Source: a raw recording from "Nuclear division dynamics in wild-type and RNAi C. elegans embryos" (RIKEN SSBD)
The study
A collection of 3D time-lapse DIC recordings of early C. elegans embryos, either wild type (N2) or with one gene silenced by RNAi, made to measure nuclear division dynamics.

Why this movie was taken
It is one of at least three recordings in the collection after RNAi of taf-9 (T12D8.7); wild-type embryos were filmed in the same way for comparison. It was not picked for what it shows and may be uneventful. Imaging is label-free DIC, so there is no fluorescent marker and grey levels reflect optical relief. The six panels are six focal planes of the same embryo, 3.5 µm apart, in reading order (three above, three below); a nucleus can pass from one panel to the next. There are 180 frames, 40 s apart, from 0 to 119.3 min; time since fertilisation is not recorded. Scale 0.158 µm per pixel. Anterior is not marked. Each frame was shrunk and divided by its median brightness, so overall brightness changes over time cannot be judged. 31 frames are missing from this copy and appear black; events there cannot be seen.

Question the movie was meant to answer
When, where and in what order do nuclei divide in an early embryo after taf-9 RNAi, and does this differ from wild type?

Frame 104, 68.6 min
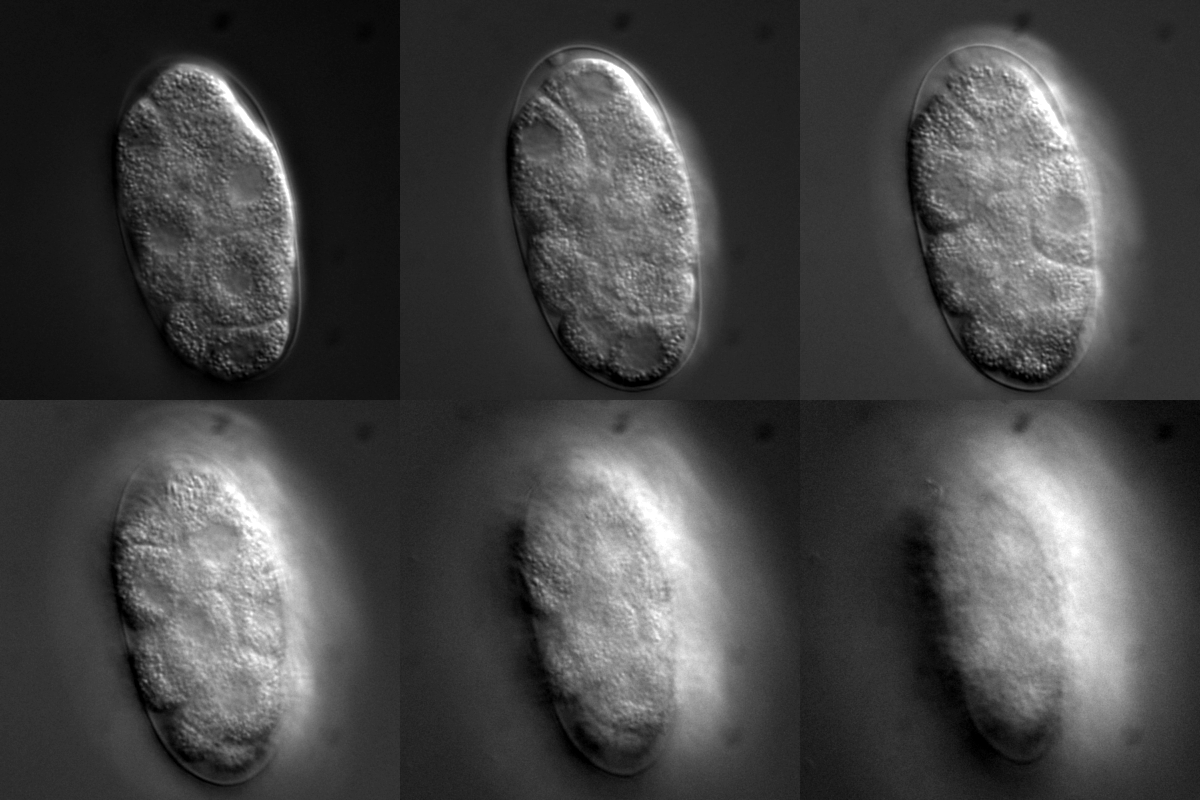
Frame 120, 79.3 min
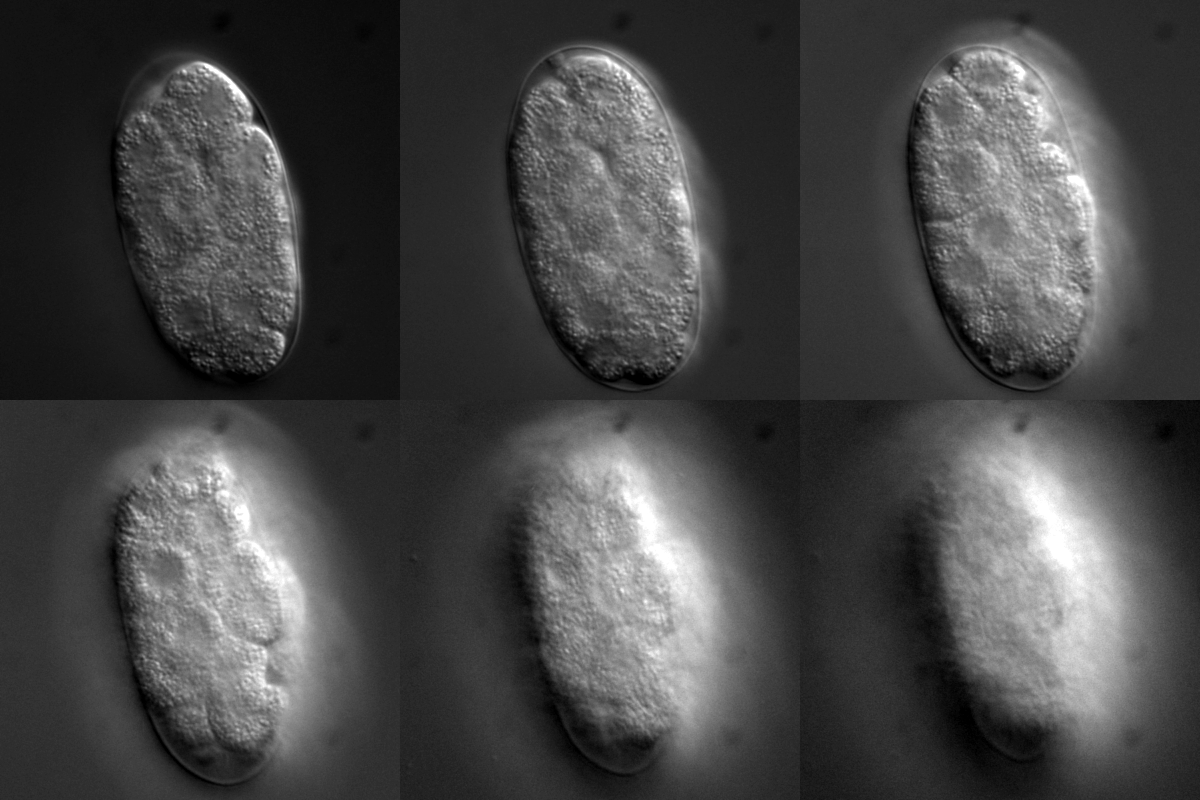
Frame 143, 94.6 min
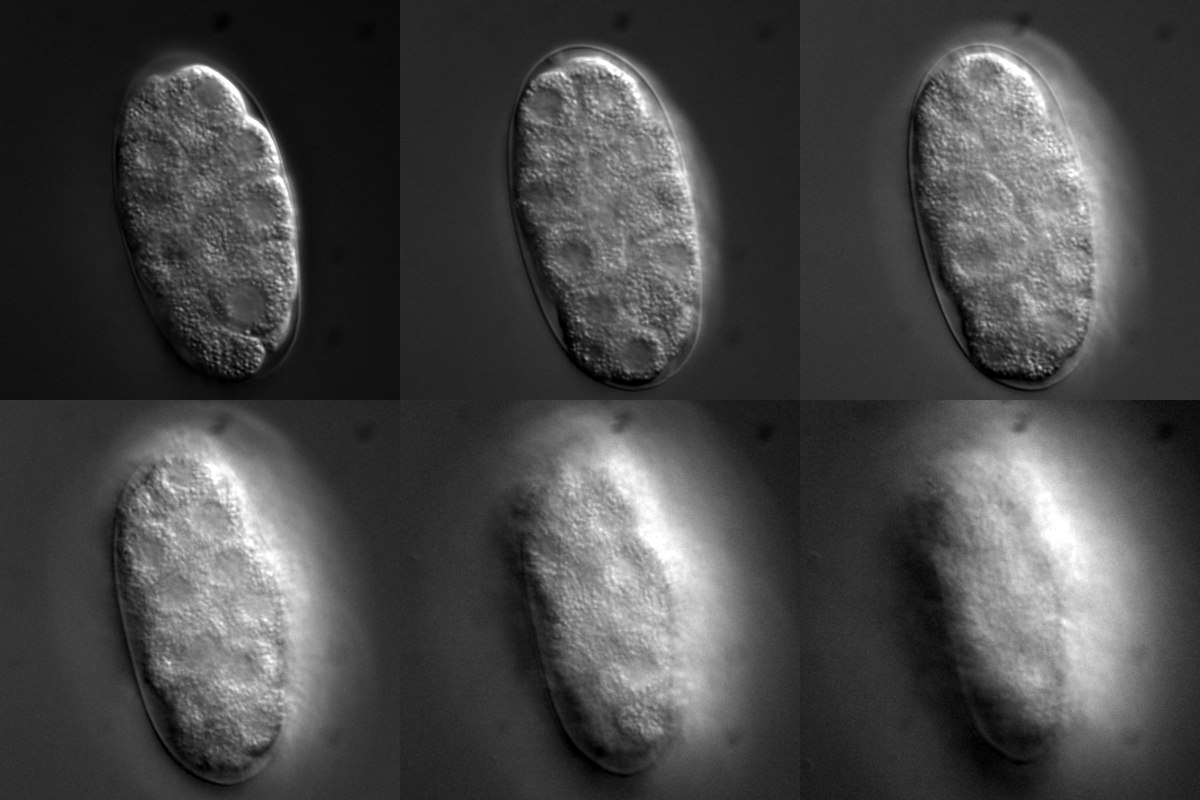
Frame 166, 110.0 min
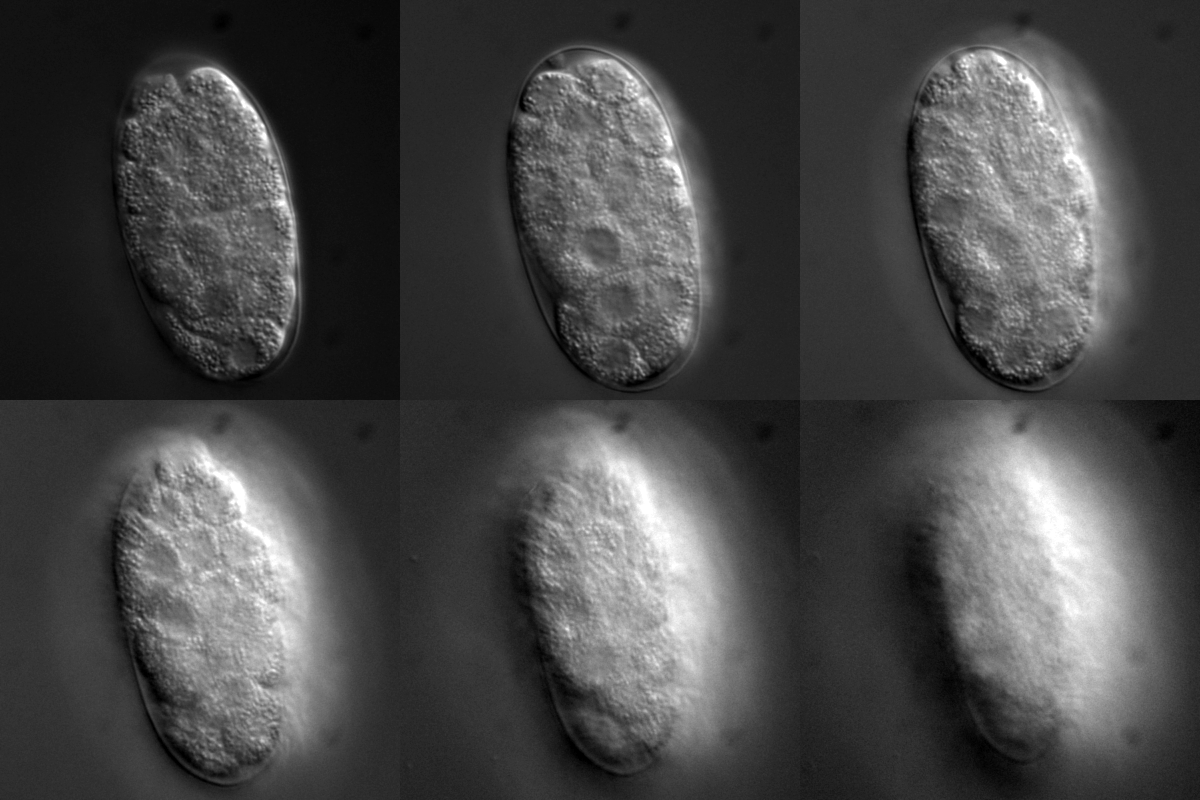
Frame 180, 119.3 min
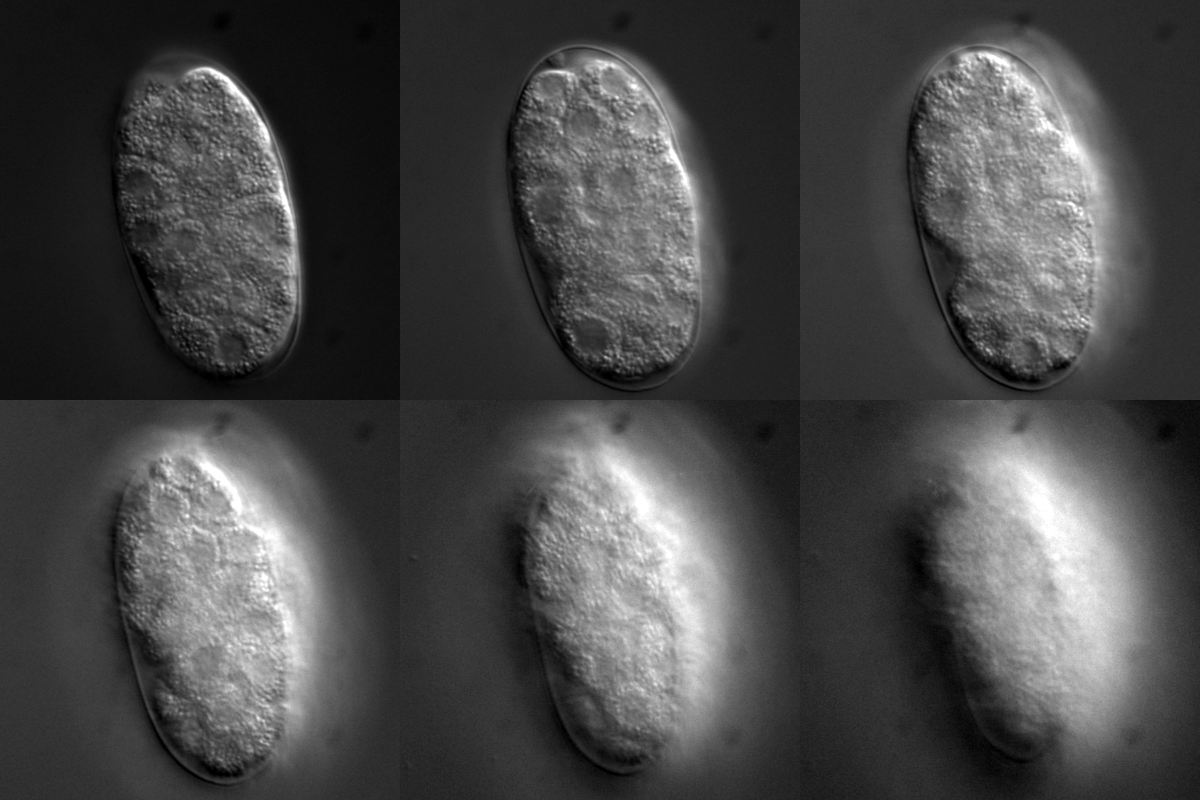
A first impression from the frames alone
Gut precursors pause longer than published wild type while this embryo's other clocks look normal. Seen: E loses its nucleus at about 67 min. The two nuclei followed as Ea and Ep stay round through the AB round at 106-108 min and disappear only at about 116-118 min, so the cycle lasts about 50 min and they enter mitosis about 28 min after the MS daughters. Published wild type, already cited in the notes (PMC4152275), is 42 ± 2 min and about 19 min. Internal control: the MS daughters (about 24 min) and sixteen-cell AB cells (about 29 min) match wild type, so a slow or cold embryo does not easily explain it. The sign is unusual, because losing gut fate or zygotic WEE-1.1 should shorten the pause. Inference: partial TAF-9 loss may lower a zygotic mitotic activator more than the inhibitor, or delay the end of the pause. This is one embryo, and identity rests on tracking through DIC planes with missing frames.

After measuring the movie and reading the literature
Long gut pause, but AB cells slow too
In this one taf-9 RNAi embryo the two gut precursor cells do wait about 50 minutes before dividing, but its main (AB) cell lineage is also 12-22% slower than in the one wild-type embryo read the same way, so a gut-specific effect is not shown.

First, what could not be done. The tests this claim needs are the E2, 2MS and AB16 times in the other taf-9 embryos and in several same-day wild types. E2 was timed in only 1 of 3 taf-9 movies and 1 of 3 opened wild types, because a picture limit stopped viewing. No same-day wild type is offered, and the source paper was not found.

The gut of C. elegans comes from one cell, E. Its daughters Ea and Ep pause before dividing. The first reader proposed that this pause is selectively stretched after taf-9 RNAi.

The core observation holds in this embryo. E lies between MS and the C/P3 pair and loses its nucleus at about frame 101. Both late nuclei trace back to that division. Ea enters mitosis at about frame 175 and Ep at about 178: cycles of about 49 and 51 min. The MS daughters take about 22 min and divide 29-31 min before the gut pair.

The interpretation depends on the other clocks being normal, which was judged against published embryos. In wild type 030204_03, read the same way, Ea and Ep take 42-43 min, the MS daughters about 20 min, and the gap is 23-24 min. The gap is already longer than the published 19 min, which exaggerated the difference.

The AB lineage is slow too. Its AB16 cycle is longer than wild type by 22% (median score of tracked nuclei), 18% (by eye) or 12% (single nuclei); Ea/Ep are 17-22% longer. The gut pause divided by AB16 differs from wild type by -2%, +1% or +9% in these three readings. A taf-9 sibling also has a long AB8 cycle.

Several measurements go the other way. MS and E cycles are not slow (0.94x, 0.97x), the MS daughters are only about 7% slow, and by that clock the gut pause is about 11% long (2.3 versus 2.1). One AB reading leaves a 9% excess. Each event is good to one or two frames, so these excesses are not clearly beyond error or the unmeasured wild-type spread, but a small gut-specific part is not excluded.

The best reading is slowness that includes AB and the gut pair alike. Ho et al. state that slowed embryos keep relative timings. The cause is untested: temperature, batch or taf-9 are not separable, and mechanism was not examined.

Excerpting did not create the pause: the panels are real focal planes, no frames are duplicated, and 31 black frames shift events by one to three frames, not eleven.

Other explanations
1. Gut-selective lengthening after TAF-9 loss: about 8%. For: E2/2MS +11%, E2/AB16 +9% in one of three readings, MS and E not slow. Against: the other two E2/AB16 readings show no difference, AB is slow too; n=1 against 1.
2. Slowing of AB and E2 after zygotic transcription starts, a general effect of TFIID loss: about 15%. For: AB8, AB16 and E2 slow while E and MS are not. Against: by eye AB4 is already about 12% longer (15.3 versus 13.7 min).
3. Ordinary embryo-to-embryo spread in E2 and AB timing: about 12%; untested, since only one wild type was timed.
4. Misidentified nuclei: under 3%; both trace back to E.
5. Artefact: about 2%. The movies are six real focal planes, not projections. Missing frames, shrinking and median scaling can shift an event by 1-3 frames, not 11-13; no duplicate frames were found.

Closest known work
Nearest: PMC4152275 (Robertson 2014; passages opened): lineaged wild type has 2E 42 ± 2 min, 2MS 24 ± 1 min, 2E about 19 min after 2MS; wee-1.1 mutants shorten 2E to 32 min. Same: same cells and measure. Differs: opposite direction, different gene; its 2MS and gap differ from this microscope's wild type (about 20 and 23-24 min), so it is a poor yardstick here.
PMC4501849 (Ho 2015; passages opened): RNAi screen of division asynchrony. It states that slowing embryos by temperature or mutation lowers overall pace while relative timings are maintained, citing Schnabel 1997 and Nair 2013. Same: close to what E2 and AB do here. Differs: MS and E do not fit it; no taf-9 statement was seen in the passages returned.
PMC9641140: abstract only, background on gap phases. A search for taf-9 in C. elegans found nothing relevant.
Left as new: only two timing values for one taf-9 embryo; no new phenomenon.

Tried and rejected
Counting all nuclei per frame: too noisy. Automatic linking and loss histograms in six movies: no clear AB rounds and no secure identities in most; long tracks at the embryo edge are false. A nucleus in taf-9 070220_02, first taken as possible Ep (frames 114-158), was rejected because it appears only at frame 115, with the AB round. Wild-type Ep backtracking jumped at about frame 133 and was not used; the tracklet from frame 85 and the Ea track back to E were used. AB nuclei in a check and a check were chosen by position, not by full lineage, and some tracks jump, so AB timings are group values. Further viewing was blocked by the picture limit.

